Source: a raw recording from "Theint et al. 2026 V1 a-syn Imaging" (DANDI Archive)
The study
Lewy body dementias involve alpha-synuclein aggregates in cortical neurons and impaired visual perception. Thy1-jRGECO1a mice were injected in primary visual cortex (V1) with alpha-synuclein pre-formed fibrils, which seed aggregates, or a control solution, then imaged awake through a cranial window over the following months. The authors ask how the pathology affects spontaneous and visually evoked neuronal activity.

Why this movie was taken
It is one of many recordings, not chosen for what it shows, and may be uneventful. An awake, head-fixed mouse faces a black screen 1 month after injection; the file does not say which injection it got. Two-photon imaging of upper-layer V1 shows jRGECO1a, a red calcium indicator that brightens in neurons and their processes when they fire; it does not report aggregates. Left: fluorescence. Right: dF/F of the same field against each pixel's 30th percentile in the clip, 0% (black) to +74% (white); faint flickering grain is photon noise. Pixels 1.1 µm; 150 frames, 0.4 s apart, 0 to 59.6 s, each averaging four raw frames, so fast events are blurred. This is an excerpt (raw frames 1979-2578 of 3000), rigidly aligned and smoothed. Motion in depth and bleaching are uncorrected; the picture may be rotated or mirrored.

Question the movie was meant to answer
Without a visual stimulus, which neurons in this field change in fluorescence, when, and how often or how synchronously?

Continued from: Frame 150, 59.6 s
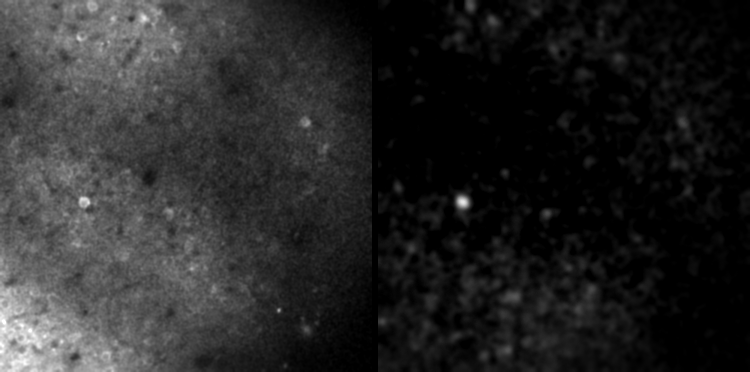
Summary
Upper-layer V1 neurons fire without a visual stimulus, driven by recurrent circuits, thalamic input and brain state. Spikes admit calcium and brighten jRGECO1a, which halves in about 110-180 ms in such mice under light anaesthesia (PMC6181368). Somatic activity stayed sparse and selective, with up to about a dozen somata bright at once while most remained near baseline.

The strongest transient was the gap cell's at 10.8 s. Recruitment from 15.6 s widened into the broadest rise of the minute at 16.8-17.6 s, still in staggered turns. About ten somata were active together at 28.0 s and again at 30.0 s. Two distant neurons were co-active at 35.6 s and 37.6-38.4 s, then switched off together by 39.2 s. After the quietest stretch (45.6-48.8 s), a rise peaked at 50.4 s and collapsed by 51.2 s. One ring-shaped soma fired strongly at the end (59.6 s).

Neuropil swung by about 20% across the whole field, sometimes within 0.4 s. The dark gap, vessel, inactive somata and a fixed bright punctum did not change with it, so these swings are probably shared activity, not depth movement, although small movements remain possible.

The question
The movie largely answers which cells change and when. Of about 120 somata that rose at least 35% above baseline, 55 had one episode above 30%, 44 had three or more and a dozen had five or more. The gap cell had eight and the upper member of the distant pair nine. Episodes lasted one to a few frames. These counts depend on the threshold, and averaging hides spike order.

Synchrony has two levels. Neuropil is coherent: one common pattern holds 83% of its regional variance, with a smaller difference between upper and lower field. Somata join it only in part: at most 11 of 98 recurring cells were active at once (17.6 s), barely above the 10 expected from time-shifted traces. Lulls such as 4.4, 23.6, 43.2, 51.2 and 55.2 s were near field-wide. Without the injection's identity, nothing can be said about alpha-synuclein.

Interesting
1. Some distant cells fire together more than chance. The pair at 35.6-38.4 s, about 140 µm apart, correlates at 0.60 over the minute, against at most 0.30 for time-shifted traces. A second pair, the cell beside the gap and one well above it, coincided at 15.6, 20.8, 28.0-28.8 and 40.8 s (0.62 against 0.33). In all, 39 pairs exceeded 0.4, against at most 11 after shifting. They may belong to small ensembles or share arousal-related input. Confidence is moderate, because one minute holds few events; the full recording with pupil and running tracking would test it.

2. The neuropil outside active cells tracks how many somata are active (correlation 0.65, no clear lag at 0.4 s). Fewer than one is active at its lowest and about seven at its highest. In V1 neuropil is known to be far more coherent than cell pairs, as if neurons filter out much of a common input (PMC5519560). I am fairly confident of the coupling, less so of its source. Axon imaging with arousal tracking would separate thalamic, long-range and local inputs.

3. A tiny bright punctum near the dim margin persists throughout, with no transient and no dimming when neuropil falls. It may be lipofuscin or sensor accumulated in lysosomes, as reported for jRGECO1a (PMC4846379, PMC6181368). I am sure it persists but unsure what it is. Spectral imaging and post-mortem LAMP1 staining could test this; the sensor does not identify it as an aggregate.

